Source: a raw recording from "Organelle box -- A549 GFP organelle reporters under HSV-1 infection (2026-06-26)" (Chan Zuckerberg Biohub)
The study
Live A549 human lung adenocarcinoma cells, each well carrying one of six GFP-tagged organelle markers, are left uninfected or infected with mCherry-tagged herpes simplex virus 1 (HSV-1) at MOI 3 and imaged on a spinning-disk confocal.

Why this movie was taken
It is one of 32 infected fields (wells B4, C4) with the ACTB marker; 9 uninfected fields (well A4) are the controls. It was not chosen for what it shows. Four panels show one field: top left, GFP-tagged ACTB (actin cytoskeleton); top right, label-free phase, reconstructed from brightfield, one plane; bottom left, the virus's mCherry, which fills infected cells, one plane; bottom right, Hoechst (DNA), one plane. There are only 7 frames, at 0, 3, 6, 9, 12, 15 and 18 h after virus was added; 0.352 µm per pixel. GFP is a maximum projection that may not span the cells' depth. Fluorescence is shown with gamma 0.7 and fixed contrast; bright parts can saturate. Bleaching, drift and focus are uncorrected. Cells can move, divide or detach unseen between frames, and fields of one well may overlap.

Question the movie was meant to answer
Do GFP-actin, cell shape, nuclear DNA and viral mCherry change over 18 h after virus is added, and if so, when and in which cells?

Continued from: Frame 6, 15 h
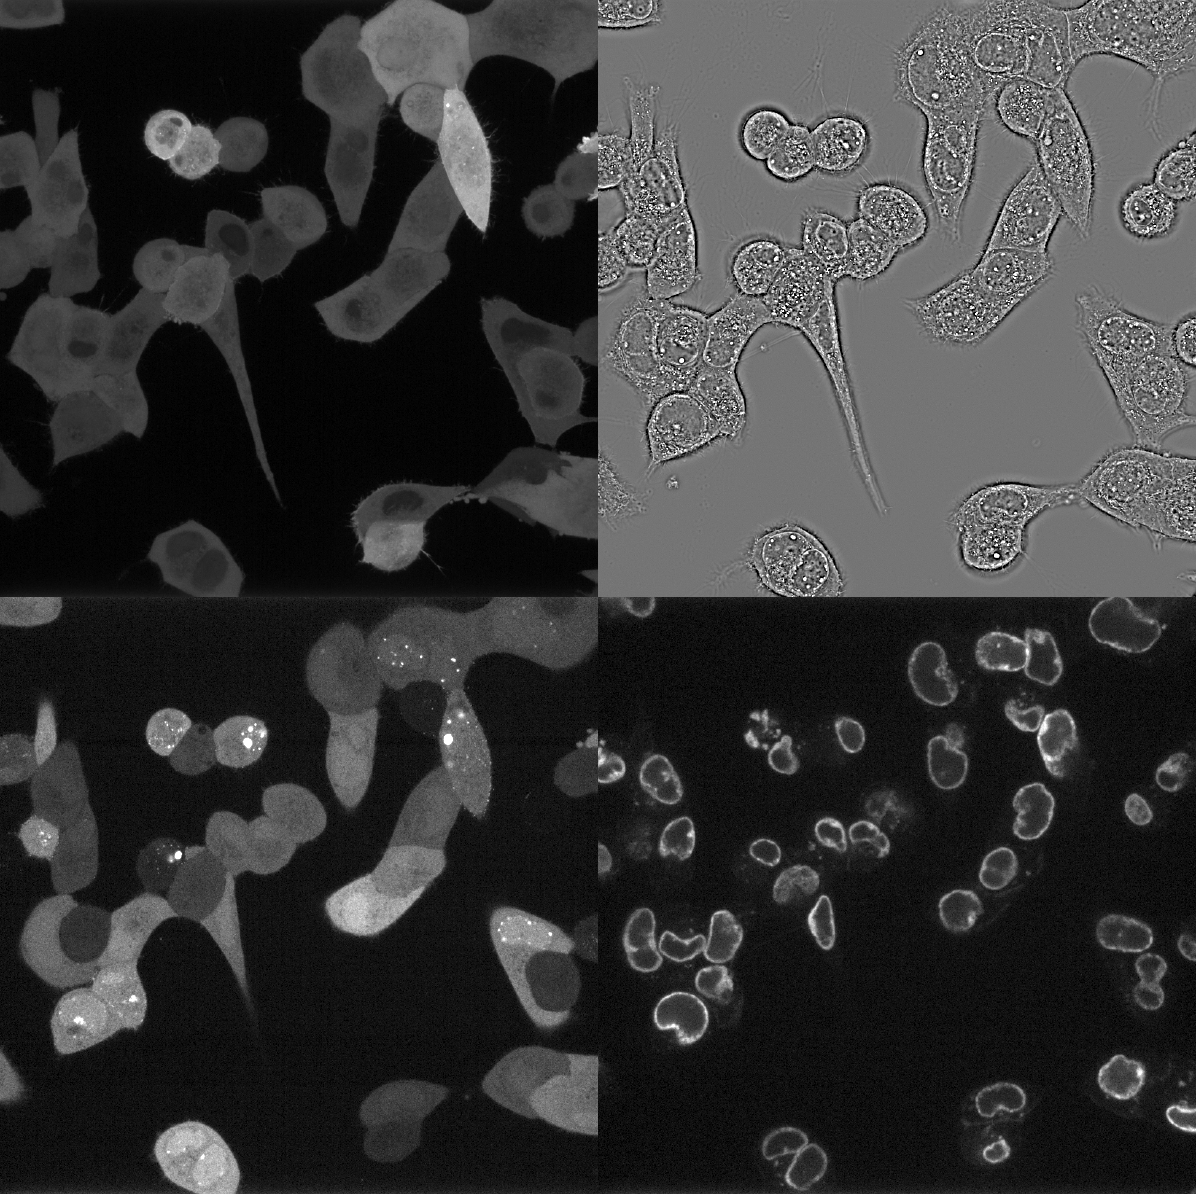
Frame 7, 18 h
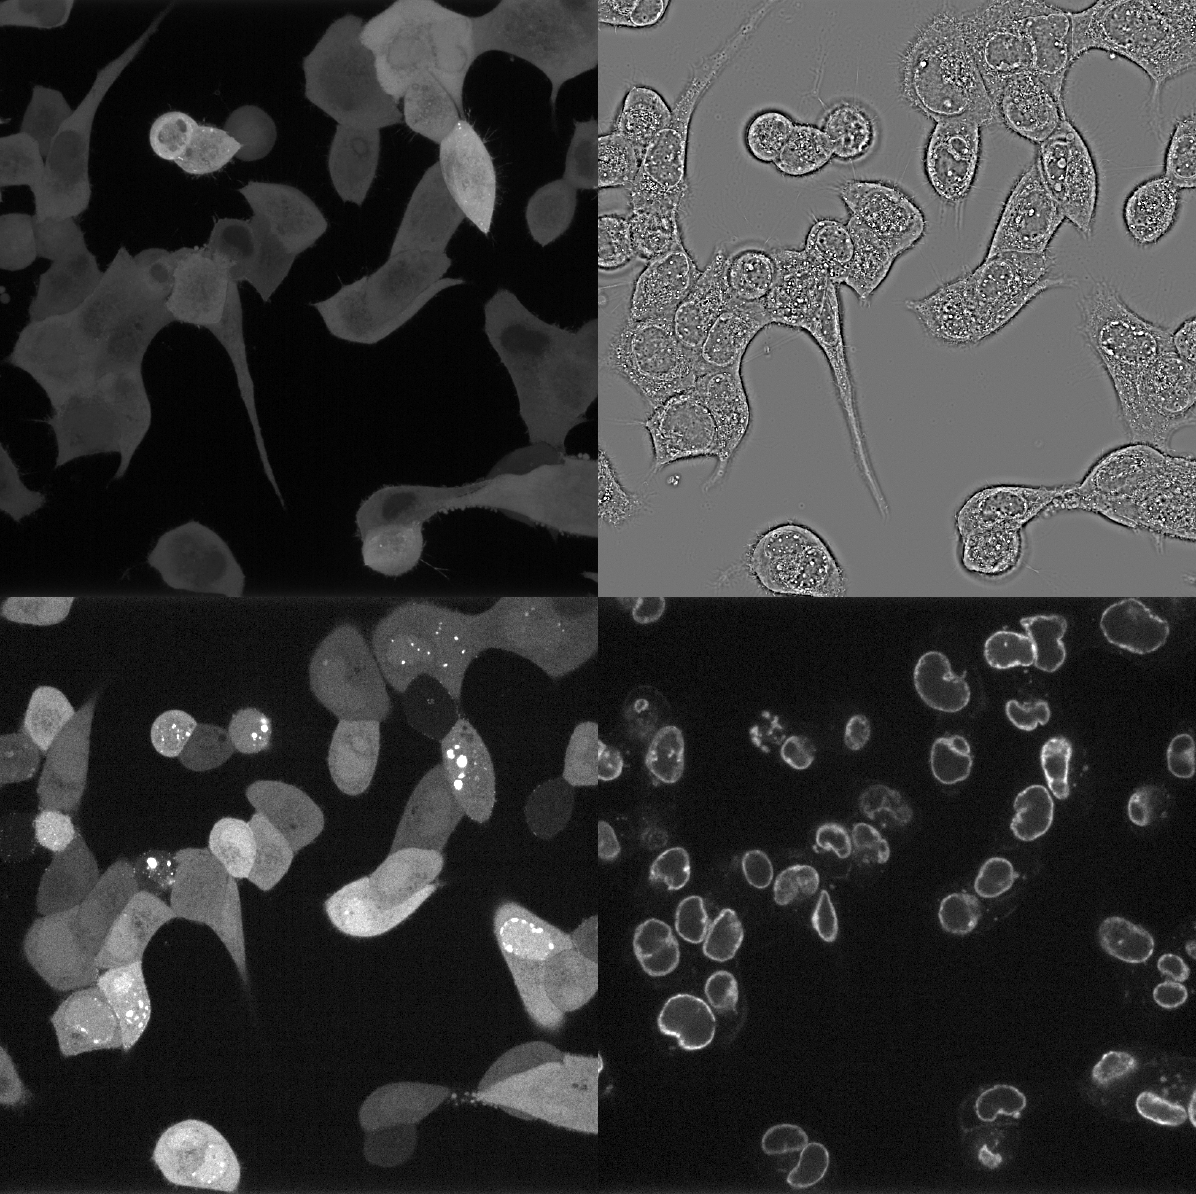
Viral gene expression is now reaching the last cells while reporter deposits grow in earlier ones. In the right-edge cell, mCherry puncta have enlarged into a ring just inside the Hoechst-stained rim, so material is collecting at the nuclear periphery. That could be viral structural protein near sites of capsid exit, or aggregates. Deposits also multiply outside nuclei, notably in a lower-left cell. The spindle cell now has several large spots, so growth or new deposits must add to the clustering I proposed at 12 h.

Late cells, including a small round one in the central clump, brighten sharply; a few remain dim.

Infected cells can still remodel actin: the lower-left clump flattens, a left-edge cell sends out a long process, and the trio's middle cell becomes pointed. Yet GFP-ACTB is slowly declining, its mean over cell-covered area now about a fifth below 9 h. Other infected fields fall alike while uninfected ones change by 6% or less, so bleaching alone does not explain it. Host shutoff (PMC7925104) or thinner, re-spread cells might. The trio's clumped nucleus persists and the lower nucleus of the lower pair looks condensed, possibly dying, but no widespread lysis is evident by 18 h. Uninfected fields show no comparable lasting rounding or Hoechst rims, so both changes go with infection, although cells cover only about 44% of this field even after partial re-spreading.

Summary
A549 cells balance actin contraction against adhesion, while HSV-1 uses the nucleus to express and copy its genome. At 0 h most cells were spread in a patchy sheet, without detectable mCherry. By 3 h cells were pulling in, and by 6 h many were balls with retraction fibres; cell cover fell from about 66% of the field to 43%. Only a few then expressed viral mCherry, weakly. Expression reached about two thirds of cells by 9 h, most by 12 h and nearly all by 18 h, at unequal levels, so infections probably ran on staggered schedules. Chromatin formed crescents or rims in some nuclei at 6 h, more at 9 h and most by 15–18 h, consistent with viral replication compartments pressing it outward, as live imaging of HSV-1 in other cells shows (PMC6832731). Shape did not follow a one-way course: from 9 h several infected cells flattened, rejoined neighbours or sent out processes, while others stayed round and cover recovered only to about 44%. mCherry deposits grew from 9 h on. One nucleus broke into clumps by 12 h and a few cells looked possibly dying, but no widespread lysis appeared.

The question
Largely answered. Viral mCherry rises from a few cells at 6 h to nearly all by 18 h, at different times and levels. DNA changes from filled nuclei to rims, visible from 6 h and widespread by 15–18 h; sharper focus after 0 h makes the earliest onset uncertain. Shape changes most at 3–6 h, mostly before detectable mCherry, then partly reverses. GFP-ACTB redistributes with shape: the typical nucleus rises from half the cytoplasmic brightness to about equal at 9 h and stays near 0.9, partly because rounded cells overlap themselves in projection. Its mean over cell-covered area also falls by about a fifth from 9 to 18 h. Two other infected fields, one in another well, behave alike. Three uninfected fields show no mCherry or lasting rims, keep dividing, nearly fill their fields and keep dark nuclear gaps with little net GFP-ACTB change over 9–18 h. These changes therefore go with infection, not with time or imaging alone. All controls come from one well, and virus cannot be separated from its inoculum.

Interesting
1. Early expressers regain adhesion. A ball in the three-cell chain with mCherry at 6 h is flat and among the brightest at 9 h. Uninfected fields show no such collapse, so general handling is unlikely; entry, early viral products or the inoculum remain. In fibroblasts, HSV-1's shutoff protein lowers expression of integrin-adhesion genes by 8 h (PMC7925104), which could loosen cells but does not explain recovery. The re-spreading is fairly certain, its cause unknown. Test: frequent imaging of mock, UV-inactivated and live virus, with adhesion markers.

2. Chromatin margination and reporter level are uncoupled. The lower tethered pair has weak mCherry at 15–18 h, yet its upper nucleus is a clear rim. Replication may outpace reporter accumulation, or cells may differ in late expression. Moderately sure, given one focal plane. Test: ICP8 staining with single-cell tracking, with and without a viral polymerase inhibitor.

3. mCherry gathers in distinct places: a ring inside one nuclear rim, large cytoplasmic deposits in other cells, and, at 18 h, beads along the bridge between the lower pair and its bright neighbour. These could be assembly or transport sites, aggregates, or swellings of a thin process. The locations are clear, the meaning speculative. Test: identify the tag, then capsid co-staining, electron microscopy and fast bridge imaging.

